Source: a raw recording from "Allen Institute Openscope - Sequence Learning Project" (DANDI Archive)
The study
Head-fixed mice on a running wheel passively watch three 2 s natural movie clips (A, B, C) while four visual cortical areas are imaged at two depths each. Sessions in random order come before and after training sessions, in which A-B-C repeats for 50 min, followed by 20 min of random order. The study asks whether cortical neurons come to predict a learned sequence, and whether this is common to several areas.

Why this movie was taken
It is one excerpt of many, not chosen for its content, and may be uneventful. Mouse 688426 (female, 148 days, Cux2-CreERT2;Camk2a-tTA;Ai93) is 45 min into a training session, repeats 452-462 of 500, with two earlier training sessions on record. Two-photon imaging of lateromedial visual cortex (LM), 155 µm deep; GCaMP6f in upper-layer excitatory neurons brightens when a cell fires. Left: fluorescence, fixed contrast. Right: same field as dF/F against each pixel's median in this clip, 0% black to +83% white; flickering speckle is noise. 142 frames over 59.32 s, about 0.42 s apart, each averaging 4 raw frames; motion-corrected, cropped, shrunk and smoothed; pixels 1.2 µm. Clips change every 2 s (B at 0.8 s, C at 2.8 s, A at 4.8 s, and so on). Running speed is near zero except about 39 cm/s on average at 42-45 s.

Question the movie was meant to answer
Which cells, if any, change in fluorescence, and is any change related to the clips or to running?

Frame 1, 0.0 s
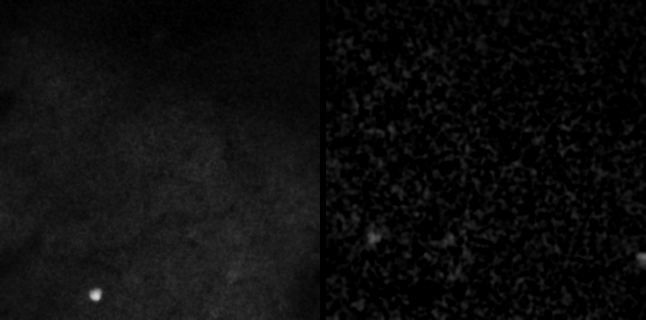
These are excitatory neurons in the upper layers of LM, a higher visual area that receives input from primary visual cortex and, in general, feedback from other areas. When such a neuron fires, calcium enters through voltage-gated channels and binds GCaMP6f. Fluorescence rises within tens to hundreds of milliseconds and fades over roughly a second, so each 0.42 s frame mostly reports bursts; in mice of this genotype, even high-resolution imaging caught only about 40% of single spikes (PMC8060029). Upper-layer cells usually fire sparsely, kept in check by local inhibition, and running can change their gain. After hundreds of A-B-C repeats, the test is whether any cell responds reliably to one clip or anticipates the next, or instead follows the later run.

At this moment the mouse is still and clip A is on screen. The population is mostly quiet: a dim haze, probably from neuropil and out-of-focus processes, hides most resting somata, and dF/F is largely noise. One soma-sized spot and one at the field's edge stand modestly above their medians, with a fainter patch between them, suggesting weak activity or decaying calcium. The single very bright cell shows no matching dF/F rise, which means only that it is at or below its median for this clip; high indicator content or persistently raised calcium could explain its brightness. One frame cannot link any of these signals to the clip.

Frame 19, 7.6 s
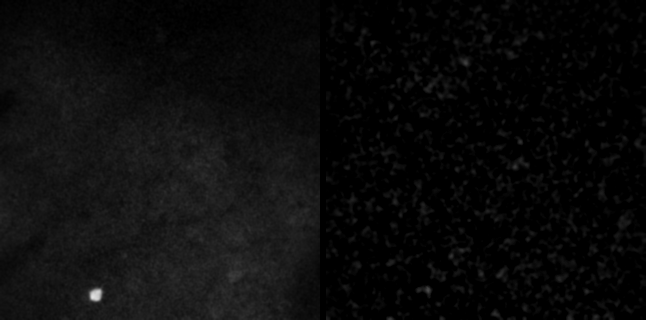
Three neurons fire strongly while the mouse sits still, amid brief, weak activity in a few others. Early in clip C two previously dim cells, on opposite sides of the bright neuron, flare together at 3.4 s. One starts to brighten as C begins and is back near baseline by 4.2 s, as expected after a short burst. The other peaks at 3.8 s with short processes lit, and its ring-like soma fits GCaMP6f excluded from the nucleus. Its signal falls to about a quarter by early A, rises again at 6.3 s, probably through a few further spikes, and is almost gone during B. The pair may share input from C, but one coincidence proves little.

About 1 s into clip A, at 5.9 s, the persistently bright cell more than doubles its somatic brightness and its long radiating dendrites light up, probably as back-propagating spikes open calcium channels along them. By 7.2 s the dendritic signal is gone while the soma stays bright; thin dendrites generally clear calcium faster. The cell had dimmed steadily before this burst, and its high median hides such somatic changes in dF/F. Its filled soma may mean indicator in the nucleus, which would slow decay.

None of this needs running, but one occurrence each cannot show clip tuning or prediction.

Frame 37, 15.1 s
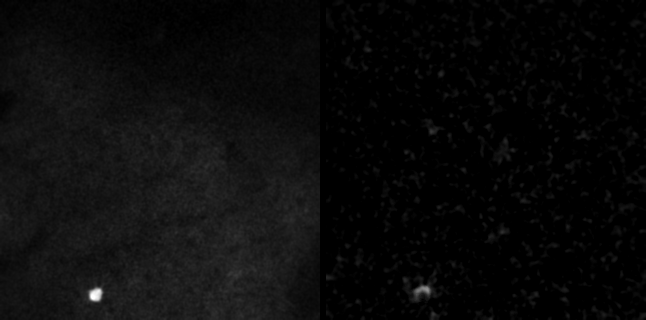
The population stays sparse while the mouse sits still, with a few neurons taking turns. At 9.3 s, about half a second into clip C, a quiet cell with a darker centre flares strongly and is nearly clear by 10 s, consistent with a short burst. Weaker, briefer signals appear in two other cells during A at 12.2 s.

The persistently bright neuron loses fluorescence from B through C and A, levelling off between about 12 and 13.5 s, probably as calcium is cleared between bursts. About 1 s into the next B, two neighbouring somata flare, one much more strongly. As they fade at 14.3 s, late in B, the bright neuron bursts: its soma more than doubles in brightness and long dendrites light in several directions, probably through back-propagating spikes. The dendrites are almost clear by 14.7 s, and by 15.1 s, early in C, the soma is already dimming. The three cells may share input, but coincidence is possible.

The bright neuron's earlier burst came about 1 s into A, yet it is dim at that point one cycle later. Neither of the cells that flared together in the first C visibly fires in the next C, and the 9.3 s cell was silent in the first. All this argues against reliable clip-locked firing, though it does not exclude occasional responses.

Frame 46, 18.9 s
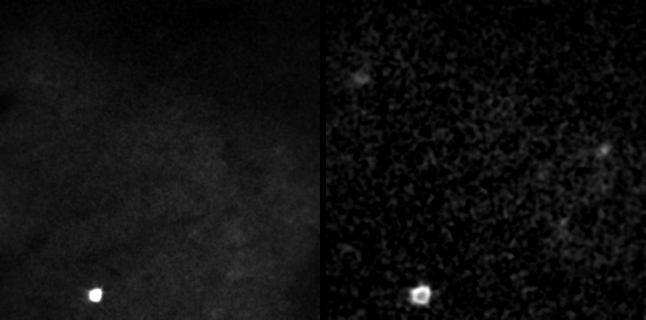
The persistently bright neuron fires another strong burst while the mouse stays still. Its soma dims after the late-B burst until 15.6 s, then brightens sharply. At 16.0 s, in the second half of C, many dendrites are lit, some reaching far from the soma, probably because back-propagating spikes admit calcium throughout the nearby arbor. That signal persists at 16.4 s and is gone beyond the proximal stubs by 16.8 s. Dendrites light again at 17.7-18.1 s, mid-A, less extensively, consistent with a smaller second burst, then fade while the soma stays high. A slight focus shift could sharpen the abrupt dendritic loss. The soma's dF/F is stronger at its rim than its centre, which would fit a slower or smaller nuclear calcium change.

Its earlier bursts came about 1 s into A and late in B, so firing in C and then mid-A further weakens clip locking.

By 18.9 s, faint spots and diffuse signal appear elsewhere. The diffuse rise starts in late A, before B, and may be weak neuropil activity, but anticipation cannot be inferred from one occurrence.

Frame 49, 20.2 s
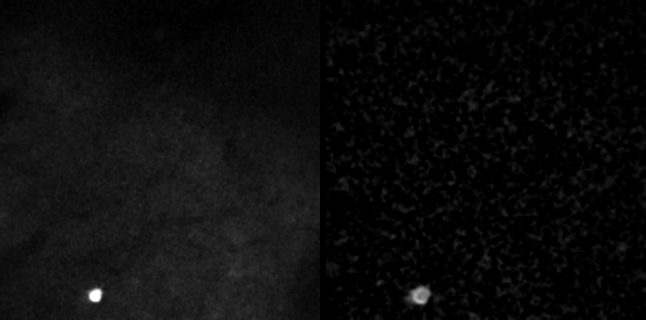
The population quietens while the mouse sits still and clip B plays. The faint spots near B onset have faded into the noise by 19.4 s, as expected after a few spikes with no further firing. The weaker diffuse signal also declines through 20.2 s, probably as neuropil activity subsides, though a small brightness or focus change could contribute.

The persistently bright neuron loses somatic calcium gradually. Its dF/F rim dims most, so rim and centre become more alike, while its dendrites show no new flare. This fits clearance from the cytoplasm with little new bursting, and a nuclear signal that changes more slowly. Decay over more than a second is slow for GCaMP6f; sparse further spikes or strong calcium buffering by abundant indicator could prolong it.

The two neighbours that flared about 1 s into the previous B do not visibly do so at 19.8 s. Like the C-responsive cell, they are not reliably driven by their clip on every repeat.

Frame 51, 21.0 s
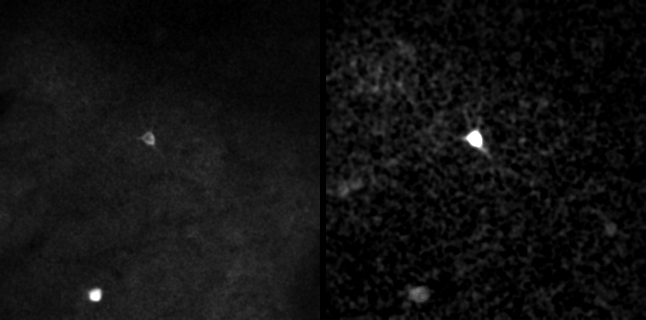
A neuron that was silent a frame ago fires a strong burst around the switch from clip B to C, while the mouse sits still. Between 20.6 and 21.0 s its soma goes from invisible to beyond the top of the dF/F scale, and short processes light up around it. The tapering, roughly triangular soma suits a pyramidal cell, and its darker centre fits GCaMP6f kept out of the nucleus. The lit processes are probably proximal dendrites admitting calcium as spikes back-propagate.

C began at about 20.8 s, so a fast onset response is possible, but late-B firing or spontaneous activity would look the same at this frame rate. Later C onsets must decide.

Diffuse signal also rises, mostly away from this cell, with weak spots near both side edges, suggesting modest neuropil and local activity. The persistently bright neuron keeps fading, consistent with calcium clearance without a new large burst.

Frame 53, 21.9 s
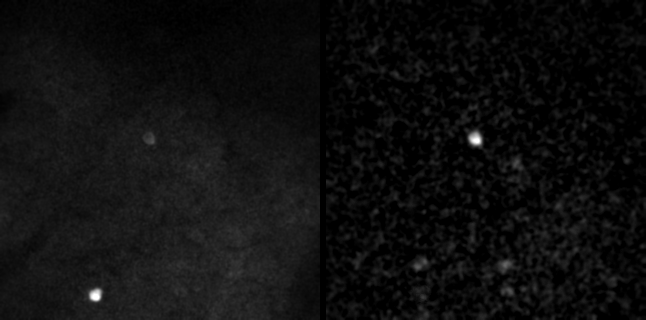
The neuron that fired around the B-to-C switch is now clearing its calcium, with no sign of a second large burst while the mouse sits still. Its proximal processes are almost gone by 21.5 s, while its soma stays beyond the dF/F ceiling until then and falls clearly by 21.9 s, about 1.1 s into C. Thin dendrites have more membrane per volume, so pumps probably empty them sooner. The decline over roughly a second suits GCaMP6f after a short burst, and suggests the cell did not keep firing strongly through C.

The weak spots near the side edges are gone by 21.5 s, and a few others appear by 21.9 s, perhaps from sparse spikes in different cells. The diffuse signal fades from one side of the field and rises weakly on the other, which may reflect local neuropil activity or a slight focus tilt. The persistently bright neuron returns to about its median, consistent with continued clearance.

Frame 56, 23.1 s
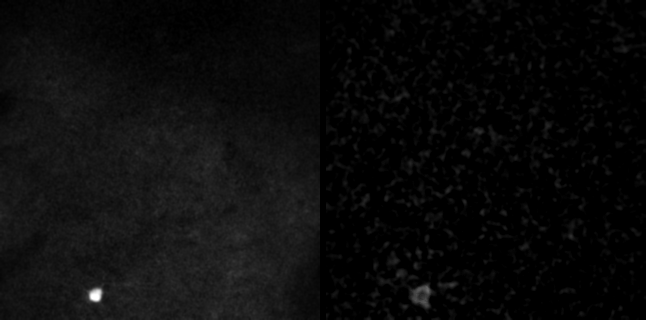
Activity passes briefly through a few neurons, then the persistently bright cell fires again, all while the mouse sits still. The cell that burst around the B-to-C switch keeps clearing calcium: its soma weakens to a faint ring by 22.7 s and merges with the noise by 23.1 s, so it shows no second large burst. The stronger of the two neighbours that flared in B at 13.9 s flares again at 22.3 s, this time late in C and without its partner, and is almost gone by 22.7 s. A weaker cell beside the B-to-C cell then lights; it is the neuron that flared early in C at 9.3 s. Both signals fade within about a frame, consistent with a few spikes each, and neither keeps to its earlier clip phase. Shared input could explain this cluster, but so could chance.

At 23.1 s, about 0.3 s after A begins, the persistently bright cell's rim rises above its median and short nearby processes light up, which fits a new burst admitting calcium into cytoplasm and proximal dendrites before any clear nuclear rise. An A-onset response is possible, but its earlier bursts came mid-A, late in B and in C, which argues against a fixed clip phase.

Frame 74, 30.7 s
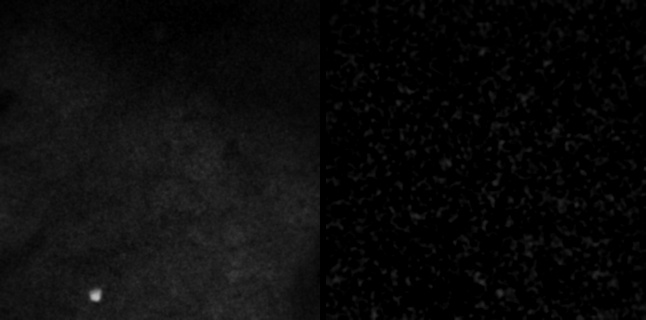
The persistently bright neuron builds to another strong burst, then slowly clears its calcium as the mouse sits still. Long dendrites are lit from 23.6 to 24.4 s, probably through back-propagating spikes, and by 24.4 s, late in clip A, the soma passes the dF/F ceiling, brightest around its rim. The dendritic signal is gone by 25.2 s, while the soma fades through B, evens out near C onset and falls to its median or below by 28.2 s. It keeps dimming in the raw signal through the next A, suggesting little new firing and slow clearance, perhaps because abundant indicator buffers calcium.

This cell has now burst during three A presentations, with timing that varies, but also late in B and in C, and it stays dim through two other A presentations. An occasional bias toward A is possible, but reliable driving is not supported. The cell that fired around the last B-to-C switch shows no comparable flare at 26.9 s, which weakens the case for a dependable C-onset response. Elsewhere only brief, weak spots appear.

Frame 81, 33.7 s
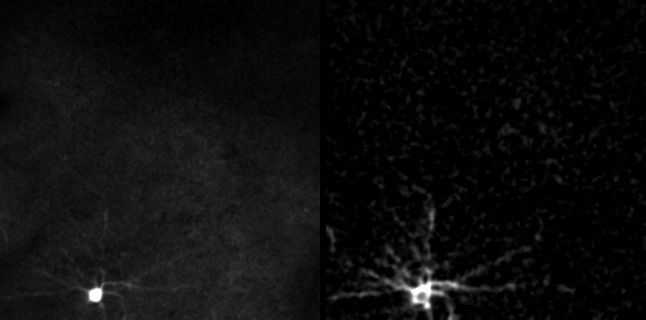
The persistently bright neuron fires its next strong burst early in clip C, again without running. It stays dim through clip B and is still dim at 32.8 s, around C onset. By 33.2 s its somatic rim and nearest dendrites rise, and by 33.7 s the soma passes the dF/F ceiling and long dendrites light in many directions. This build-up over about two frames suggests continued spiking, probably with back-propagating spikes opening calcium channels along the arbor. The soma's centre lags its rim, again consistent with a slower or smaller nuclear change.

It also burst in C three cycles ago, but about 1 s later in the clip, and it was fading through the two C presentations between, so a dependable C-onset response is unlikely. Its bouts of firing start roughly 8-10 s apart, longer than the 6 s sequence, so intrinsic excitability or slow network input may pace them, although four bouts are few.

Elsewhere, one soma glows weakly early in B and fades by 31.6 s, and another lights for about a frame late in B, at 32.4 s, suggesting a few spikes in each; the rest stay quiet.

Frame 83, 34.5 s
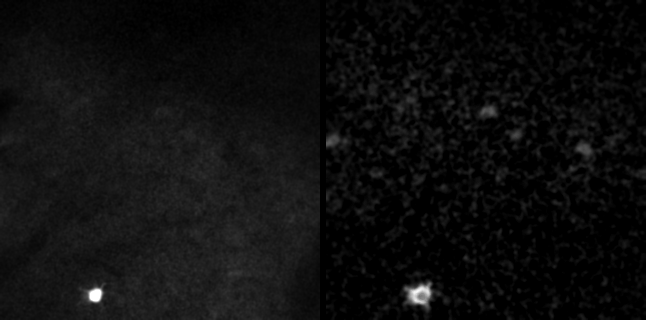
The bursting neuron stops driving its dendrites and starts clearing calcium, still without running. Its dendritic signal shrinks toward the soma: by 34.1 s most distal branches are lost in the noise while the proximal stubs and one longer process remain, and by 34.5 s only short stubs are left. Thin distal branches have more membrane per volume, so pumps probably empty them faster. Back-propagating spikes also tend to weaken with distance, so distal signal may have started smaller and simply reached the noise first. The somatic rim stays high, again lagging the dendrites, so strong bursting seems to have ended by mid-C.

At 34.5 s, about 0.3 s before A, several faint soma-sized spots appear among weak diffuse signal, away from this neuron. They may be a few spikes in several cells plus neuropil activity, though a slight focus tilt could add to the one-sided haze. Their timing before A is not evidence of prediction unless it recurs.

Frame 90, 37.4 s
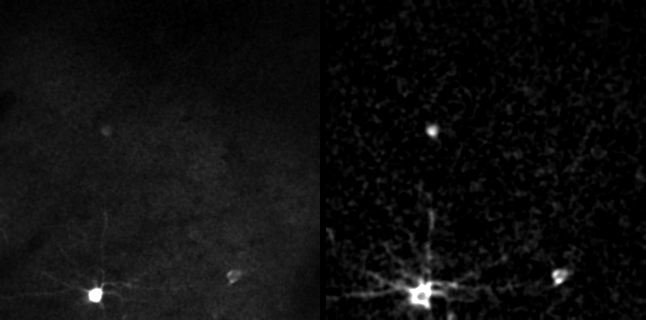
Three neurons burst in quick succession early in clip B, well before the run. During A, a few cells only glow weakly: one of the faint somata seen before A lasts until 35.3 s, and another peaks by 36.2 s and is fading by 36.6 s, consistent with a few spikes each. At 37.0 s, about 0.2 s into B, the compact soma that flared at 13.9 s in B and at 22.3 s in C flares again, then begins to dim. At 37.4 s a second soma with a darker centre lights up, which fits GCaMP6f excluded from its nucleus. This is the ring-like cell that fired in C at 3.8 s and weakly in A at 6.3 s, so it too has changed clip.

The persistently bright neuron clears calcium until about 35.3 s, then levels off through the rest of A, perhaps held up by a few spikes. It rises at its rim at 37.0 s, then lights its long dendrites by 37.4 s. Back-propagation takes only milliseconds, so this one-frame step probably marks stronger spiking rather than slow spread. This burst comes only 3.7 s after the last, so a regular 8-10 s pacing does not hold. Early B is one more phase for a cell that has already burst in A, late in B and in C, so clip locking looks weaker still. Shared input could explain the cluster, but so could chance.

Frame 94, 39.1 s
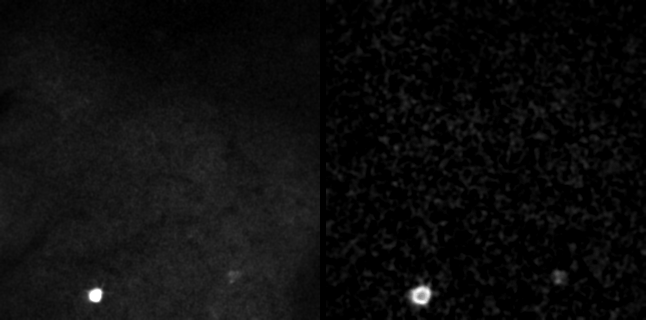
The burst cluster ends during clip B, and the three neurons clear their calcium at different rates, still without running. The compact soma is already weaker at 37.9 s and lost in the noise by 38.3 s, consistent with a short burst. The darker-centred cell keeps rising to a peak at 37.9 s, about 1 s into B, then fades to a faint patch by 39.1 s. Its later peak suggests it fired slightly longer or later than its neighbours, so any shared input did not drive the three in lockstep.

The persistently bright neuron loses its long dendritic signal between 37.4 and 38.3 s, then its proximal stubs, leaving a bright somatic rim by 39.1 s. This repeats the sequence after its early-C burst, supporting faster clearance or smaller calcium entry in thin distal branches.

C begins at about 38.8 s, yet no new soma lights up around the switch, further evidence against the earlier B-to-C burst being a dependable response.

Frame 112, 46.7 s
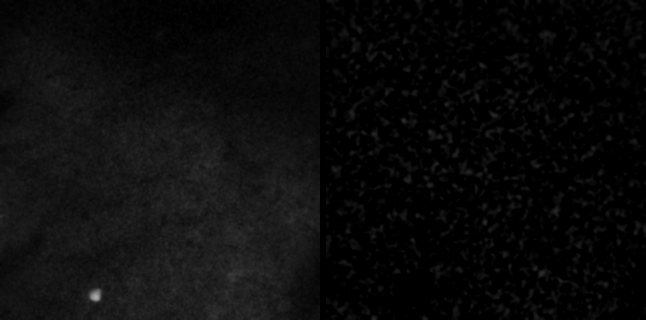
The mouse runs for the first time in the clip, yet the population stays sparse and the persistently bright neuron keeps clearing calcium. Its fading begins before the run: rim and centre even out by 40.4 s, the soma is near its median by 42.9 s, and by 46.7 s it is clearly dimmer still. Running therefore brings no visible burst here and cannot have started the decline, though it could have helped keep the cell quiet. The darker-centred cell is almost back in the noise by 40.4 s.

The strongest diffuse signal comes before the main run, at 41.2 s, about 0.3 s into A: one region brightens by roughly a tenth for a single frame, with one soma lit inside it, perhaps from neuropil activity. At 42.9 s, as the run and clip B begin, two other somata glow weakly amid patchy diffuse signal; one is the neuron that flared at 9.3 s. By 44.2 s these have faded and a different soma is lit, suggesting a few spikes in each; all are quiet by 45.4 s, and two more spots appear briefly at 46.3 s. Running often raises activity in primary visual cortex, but its sign varies across higher visual areas (PMC8967903), so a small effect either way is possible. Similar weak activity occurred at rest, and one bout shows no clear link.

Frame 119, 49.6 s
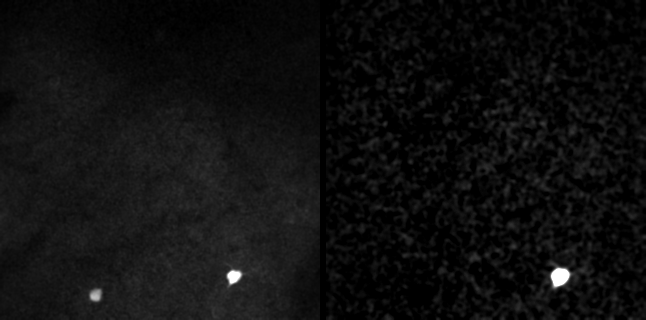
The ring-like, dark-centred neuron that fired at 3.8 s in C and at 37.4-37.9 s in B now fires its most powerful burst, starting in late A about 3 s after the run ended. Its soma glows only weakly early in A, and at 48.0 s it shows a faint, uneven patch with a darker interior, consistent with a few spikes and nuclear exclusion of GCaMP6f. By 48.4 s, about 0.5 s before B, it is beyond the dF/F ceiling with short proximal processes lit, probably by back-propagating spikes; its raw signal peaks at 48.8 s. The processes then weaken while the soma stays at the ceiling, where saturation hides whether it is still firing or already clearing calcium.

Because the burst is well under way before B, a B-onset response is unlikely. Late-A drive, anticipation or spontaneous bursting could each explain it. The cell also rose weakly late in A at 6.3 s, but most A presentations brought nothing. A delayed effect of running is possible but untested.

The persistently bright neuron stays below its median, yet its soma brightens by roughly 45% above background between 47.1 and 48.8 s, probably through a little firing of its own. Some common drive to the two is therefore possible. By 49.6 s diffuse signal rises widely, perhaps from neuropil or a slight focus change.

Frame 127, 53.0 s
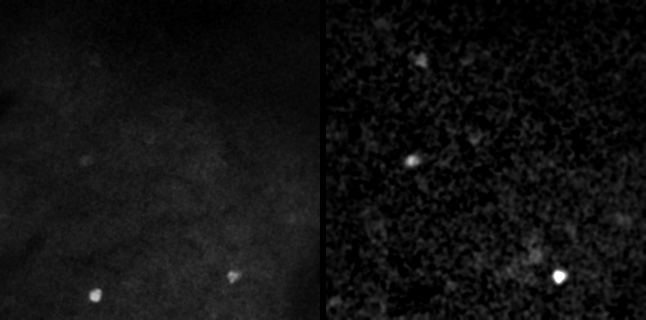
The neuron that burst across the A-to-B switch clears its calcium slowly, while other cells take turns firing, without running. Its raw somatic signal falls from 50.1 s and shows a darker centre by 50.9 s, consistent with nuclear exclusion of GCaMP6f. Its dF/F core is still at the ceiling at 53.0 s, over 4 s after the burst. The same cell lost most of its signal within about a second after its first burst in C, so this calcium load was probably larger or topped up by later spikes.

The persistently bright neuron bursts in a single step at 50.5 s, late in B and about 0.4 s before C: its soma brightens sharply and several dendrites light faintly, some reaching well beyond the soma, probably through back-propagating spikes. They are lost by 50.9 s and the soma then declines, suggesting a smaller burst than those before. It also burst late in B at 14.3 s but in few other B presentations, so neither B driving nor anticipation of C is supported.

Two somata glow during C; one is gone by 52.6 s, while the other, the weaker of the neighbours that flared at 13.9 s, dims then brightens again at 53.0 s, probably through renewed spiking. The B-to-C cell glows weakly at 52.6 s. More faint spots and diffuse signal join just after A begins, perhaps from neuropil or a slight focus change.

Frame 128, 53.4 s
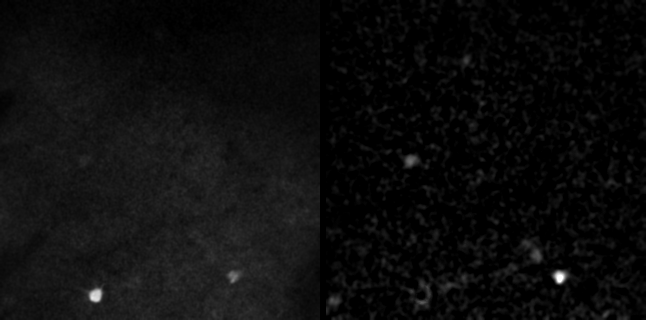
The persistently bright neuron starts firing again about 0.6 s into clip A, while most of its neighbours go quiet and the mouse stays still. Its raw soma brightens, a partial rim rises above its median, and faint processes appear close by, consistent with a new burst admitting calcium into cytoplasm and proximal dendrites before the nuclear region follows. Residual motion could shape the uneven rim, but not easily the brighter soma. This resembles its start early in A at 23.1 s, yet most other A onsets lacked it, so clip locking remains weak.

The cell that burst across the A-to-B switch keeps clearing calcium: its saturated core shrinks. A dim patch beside it persists, perhaps a weakly active soma or process. The soma that brightened at 53.0 s is already fading, and another has nearly vanished, suggesting only a few spikes each. The diffuse signal drops within one frame, so some of that earlier haze was probably a focus change as well as neuropil.

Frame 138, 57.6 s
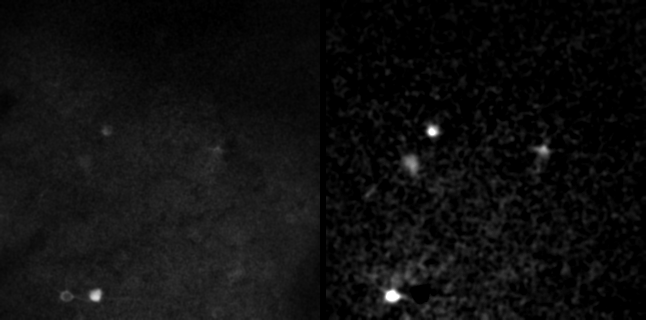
Four neurons become active together about 0.7 s into clip C, after a near-silent pause and without running. At 57.6 s a ring-shaped soma beside the persistently bright cell passes the dF/F ceiling, a compact soma is also strongly lit, and a third shows short processes. A softer patch matches the soma that glowed at 53.4 s, so it has fired again. All were lost in the noise at 56.8 s, but the compact soma and the softer patch are already faintly lit at 57.2 s, a frame ahead of the others. These two are the neighbours that flared together about 1 s into B at 13.9 s, although each has also fired without the other. Shared C input could recruit the group, as could a spontaneous network event; most earlier C presentations brought no such group. Diffuse signal rises too, perhaps from neuropil or a focus change.

The persistently bright neuron burst in late A, lighting its rim and proximal dendrites, then cleared through B and is now below its median. It is therefore not part of this group, although a thin lit process runs between it and the ring-shaped cell; that does not show a synapse. The cell that burst across the last A-to-B switch fades by 55.5 s and does not fire again at this one.

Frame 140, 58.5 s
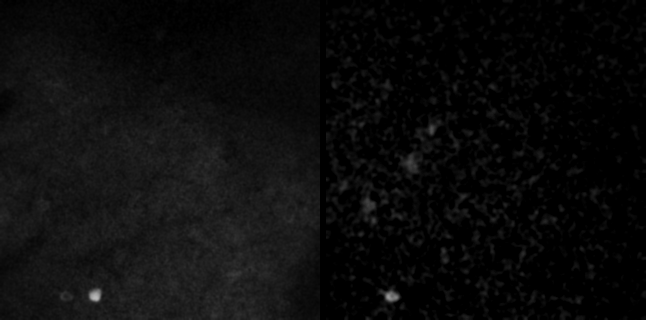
The group of four stops firing strongly and clears its calcium during the second half of clip C, with the mouse still at rest. The compact soma drops from the dF/F ceiling to a trace by 58.5 s. The third cell loses its short processes by 58.1 s, leaving a rounded soma that is then lost in noise, again fitting faster clearance from thin dendrites. The softer patch fades more gradually, and the ring-shaped cell holds its signal longest before dimming clearly by 58.5 s, probably because it took in more calcium or fired slightly longer. This looks like one brief, loosely shared event, not sustained drive by the clip.

The process between the ring-shaped cell and the persistently bright neuron fades too, with no new burst in the latter, so it probably belongs to the ring-shaped cell.

A faint patch appears nearby from 58.1 s, before A begins, but it is barely above noise and no evidence of prediction. The diffuse signal falls mostly within one frame, so a focus change may contribute.

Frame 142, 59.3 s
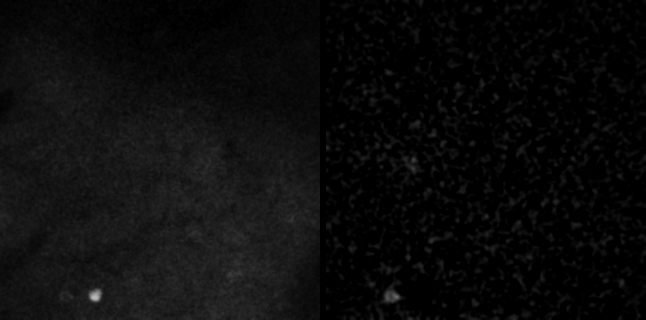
The group active in C finishes clearing its calcium as clip A begins at about 58.8 s, and the population returns to near silence with the mouse at rest. The trace of the compact soma and the faint late-C patch are gone by 58.9 s, while the softer patch lingers just above noise. The ring-shaped cell drops sharply at 58.9 s and looks slightly stronger at 59.3 s. A few spikes could explain this, but the surrounding haze also dips at 58.9 s, so a brief focus shift is at least as likely. The persistently bright neuron stays at or below its median, so this A onset brings no visible burst from it.

Over the whole minute, the persistently bright neuron burst repeatedly, in all three clips, and others fired once or a few times. No cell visibly followed a clip on every repeat or consistently anticipated the next, and the single run brought only weak activity. Ten cycles in one small field cannot exclude weak tuning or prediction.

